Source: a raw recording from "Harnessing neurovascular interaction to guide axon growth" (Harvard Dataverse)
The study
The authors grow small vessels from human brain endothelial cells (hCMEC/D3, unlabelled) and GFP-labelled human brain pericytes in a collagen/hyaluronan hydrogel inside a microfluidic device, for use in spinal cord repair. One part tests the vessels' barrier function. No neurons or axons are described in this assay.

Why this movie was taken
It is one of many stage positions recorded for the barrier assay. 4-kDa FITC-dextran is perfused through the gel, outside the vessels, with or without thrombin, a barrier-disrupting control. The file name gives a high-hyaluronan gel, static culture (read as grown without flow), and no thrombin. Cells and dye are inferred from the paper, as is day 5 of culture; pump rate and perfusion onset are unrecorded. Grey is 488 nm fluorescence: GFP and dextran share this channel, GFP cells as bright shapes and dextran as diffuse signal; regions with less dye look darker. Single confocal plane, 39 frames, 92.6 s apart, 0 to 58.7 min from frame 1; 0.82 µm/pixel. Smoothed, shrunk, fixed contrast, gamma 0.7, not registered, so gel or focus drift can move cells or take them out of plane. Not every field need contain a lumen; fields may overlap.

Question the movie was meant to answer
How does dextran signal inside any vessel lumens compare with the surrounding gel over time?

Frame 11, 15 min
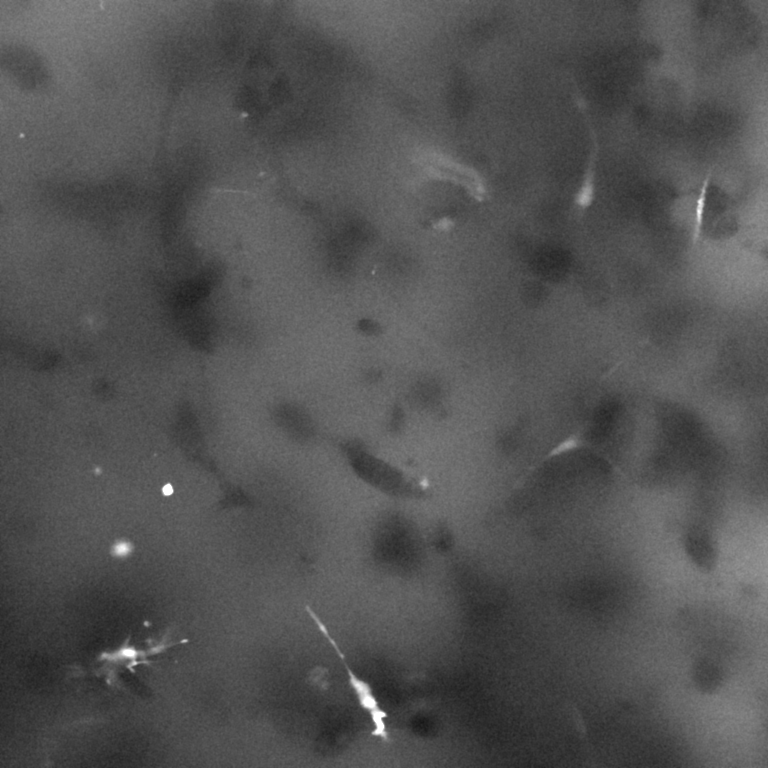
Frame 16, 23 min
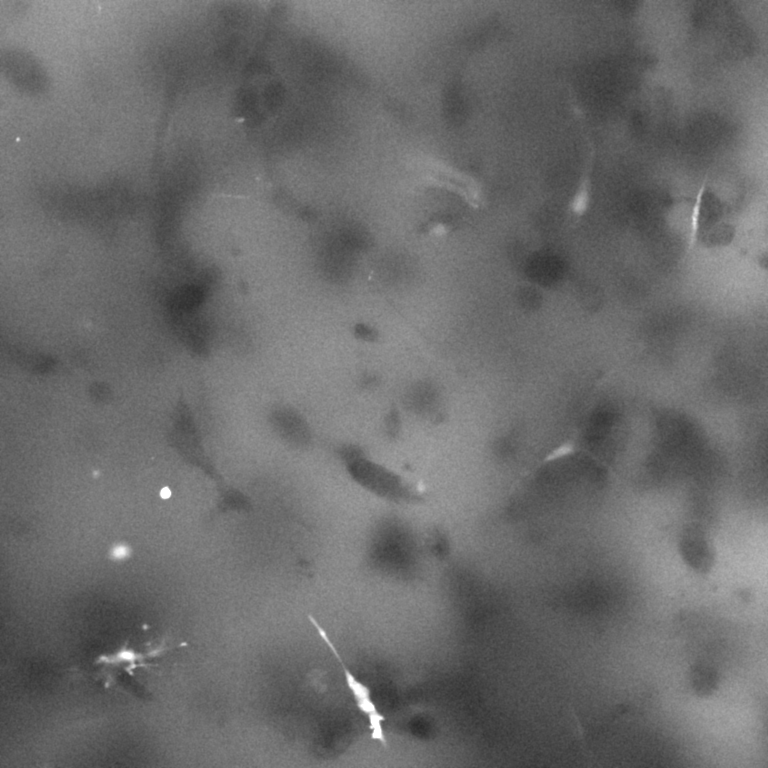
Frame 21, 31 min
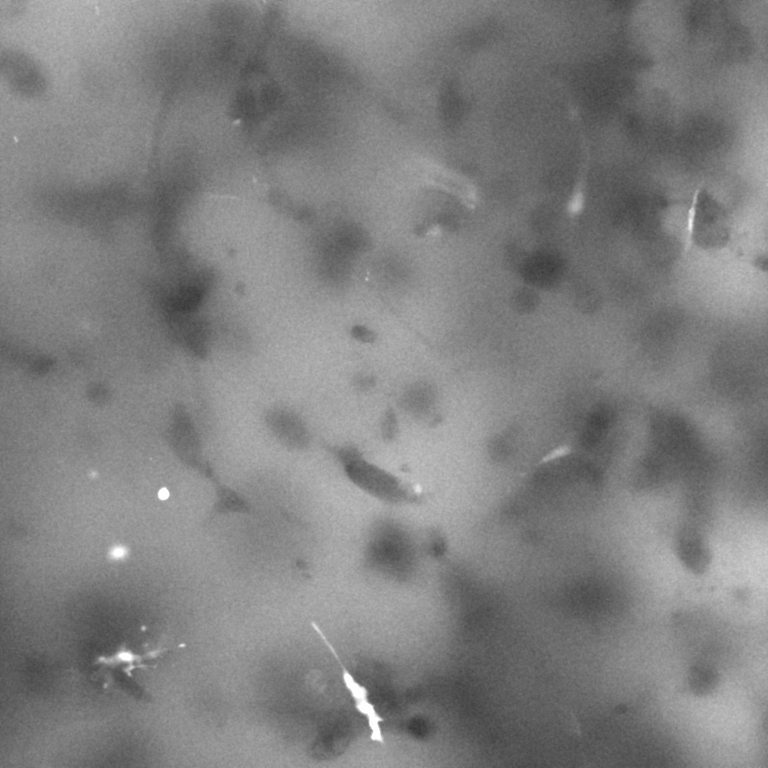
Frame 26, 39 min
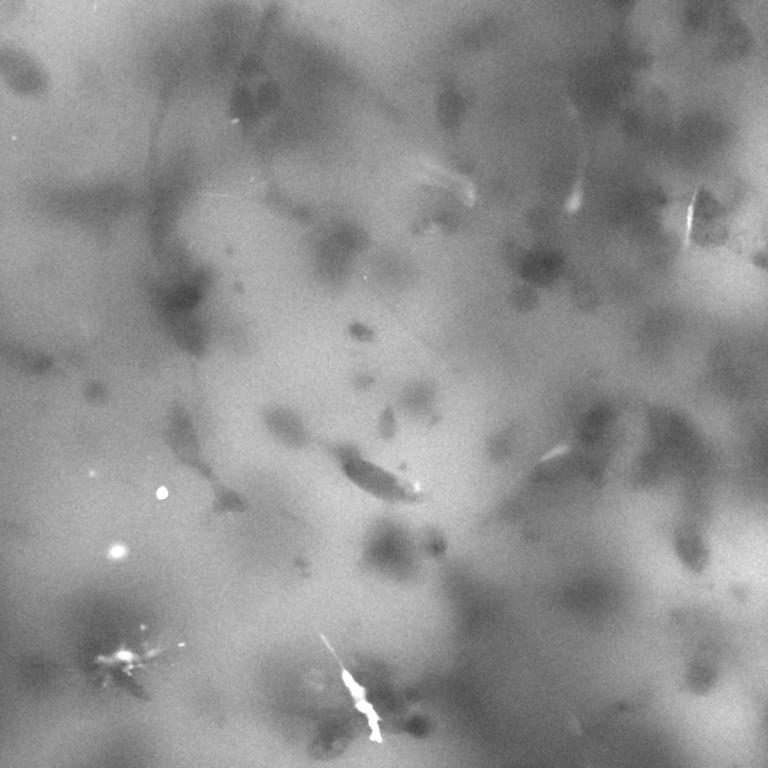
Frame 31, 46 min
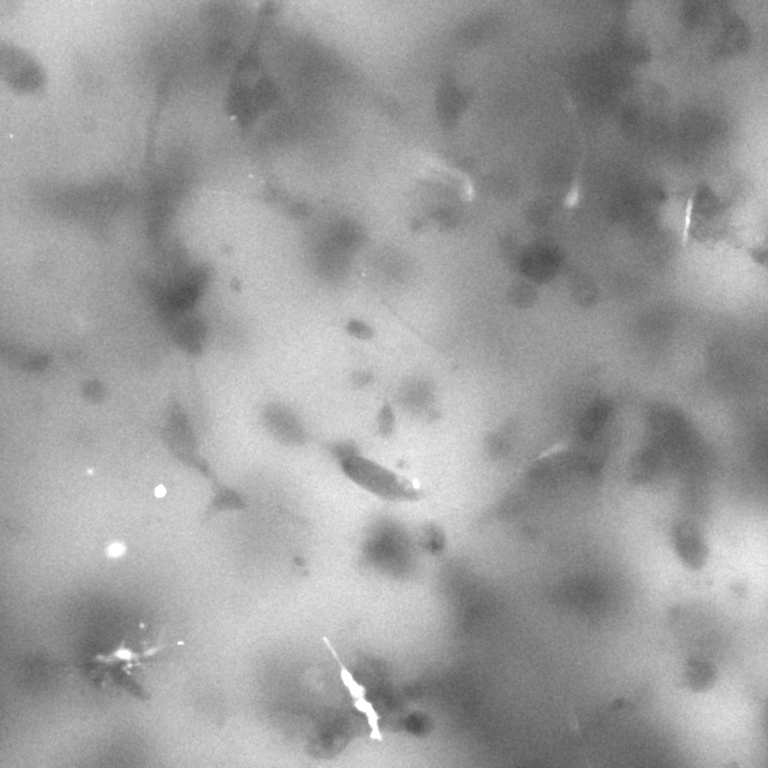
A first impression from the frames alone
One pericyte withdraws a long straight process from its tip, then stops, beside apparent unlabelled cells. Seen: the thin process is nearly unchanged until about 15 min, shortens steadily to about 42 min, then holds while the cell drifts with its neighbours. The tip moves through the gel toward the body, the bright body spreads along the process base, and a mid-process swelling stays in place until it fades. The tip is still well defined at the end, which argues against simple loss of focus. New here: as dye loads, rounded dye-excluding bodies become visible on both sides of this cell body. Established: pericytes are contractile and can extend or withdraw processes. Inference: the cell may be giving up a matrix probe and gathering toward an endothelial cluster, rather than only contracting. A response to perfusion or light is also possible. The late start and clean stop are the unusual parts.

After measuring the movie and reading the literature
One pericyte arm shortens from its tip, stops
In one cell of one recording, a human brain pericyte in a gel held a long thin arm still for about 18 minutes, its visible tip then drew back about 31 micrometres in 25 minutes and stopped, most likely a real retraction, though no depth stack exists to prove it and its cause was not tested.

No z-stack exists for this field, and that is the test that would settle the matter. The file is one confocal plane of a drifting gel, so the claim is limited to one process of one cell.

What is seen: a bright straight GFP pericyte carries a thin process whose exposed shaft is 76 um at the start. With drift removed, the tip is still for frames 1-12, moves about 31 um along its own axis between roughly 18.5 and 43 min at a mean 1.27 um/min with one short stall, then is still to the end. The rear end and surroundings shift by 1-2 px during the event.

Is it retraction or focus? For retraction: the tip edge stays about 2.4-3 um wide in the medians, which a straight tilted process could not show on so long a shaft (model), and the vacated track holds no measurable light, halo or dark ghost while the remaining shaft gives a strong signal. Against: shaft signal doubles just before onset, falls 41% during withdrawal and recovers; the fixed swelling fades before the tip reaches it; the local texture is not constant. Some focus change or redistribution of GFP is therefore likely, and a kinked process is not excluded. I put genuine retraction at about 85%.

Some of the first reader's details change. The body spread up the process base mostly before and early in the withdrawal. The dark bodies exclude dye from frame 1 and do not change with the event. The rear end does not move toward them and the tip stops without visible contact, so 'gathering toward an endothelial cluster' is unsupported and the bodies' identity is inferred.

Of 10 processes kymographed, this is the only clear case; one in field11 is possible but blurred, and most others cannot be read. One process in field06 and one in field17 do not withdraw. Two controls cannot rule out a response to perfusion, light or handling. Cause and mechanism are untested.

The source paper uses these movies for dextran exclusion. The nearest known result opened is on-the-spot extension and retraction of fibroblast protrusions in 3D collagen (PMC2764386); brain pericytes also extend and retract processes in vivo (PMC6057109), and contractile rear retraction in 3D matrix has a RhoA/ROCK mechanism (PMC6863396) not tested here. What is left is the timing of one episode in one cell: a new case of a known kind.

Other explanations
Focus or z drift of a tilted or kinked process (about 12%). For: field drifts, other cells change plane, shaft signal and swelling vary. Against: a straight tilted process in a Gaussian section has a visible length about 2.6 times its edge width (model), whereas a 31-76 um shaft here ends in a 2.4-3 um edge; no blurred remnant. A kinked process evades this argument. Larger texture change before the event is confounded by dye loading, so it is weak evidence.
Dye masking, bleaching or scaling (about 1%). Against: linearised signal in the vacated track is about zero while the shaft reads about 49; loss is tip-first and stops.
Severing or recoil (about 2%). Against: slow, delayed, with a stall and no fragment seen.
Gathering toward an endothelial cluster (about 10% as cause). For: dark dye-excluding bodies beside the cell. Against: present from frame 1, rear end does not move toward them, no visible contact where the tip stops; identity inferred.
Response to perfusion or light (about 25% as cause). For: occurs during dye loading. Against: starts late, stops while imaging continues, and one process each in field06 and field17 does not withdraw. Untestable without controls.

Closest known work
Nearest: PMC2764386 (opened). Human ocular fibroblasts in 3D collagen extend and retract protrusions on the spot, quantified in confocal z-stack time-lapse. Same behaviour and similar matrix; differs in cell type, no hyaluronan, endothelium or dextran. Left as new: only the timing of one such episode in one human brain pericyte.
PMC6057109 (opened): brain pericyte terminal processes extend and retract in vivo over days; zebrafish pericytes crawl with extending and contracting processes. Same cell class, on vessels.
PMC11219904 (opened): GFP pericytes recruit to endothelial tubes in 3D collagen, 10-min time-lapse; process kinetics not found in passages read.
PMC6863396 (opened): RhoA/ROCK and caveolae-driven rear retraction of cancer cells in 3D matrix; candidate mechanism only.
PMC6735362 (opened): cultured human brain vascular pericytes, filopodia and migration under stress.
PMC6342997 (not opened; abstract): elongate fibroblast protrusions in collagen.

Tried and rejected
Not the main cause: whole-field drift; dye masking. Argued against but not excluded: z drift. A repeated frame is unlikely, since no frame-to-frame difference is near zero. Contact-triggered stop: none visible. Dark bodies arriving or growing: contrast stable from about frame 13.
Processing: no projection was made. Smoothing, shrinking and gamma cannot move a tip 38 px. Rigid drift removal leaves 1-2 px during the event. The 10-11 frame averages in a check are used only for the residue. Late background is 204 levels, so a full +48 process would come near the 255 limit but still be visible. Taking one plane from a thick gel is the one step that could mimic the event.
The length measure in a check failed because the swelling crossed the body threshold; checks replaced it. The tip tracker is unreliable on faint processes.

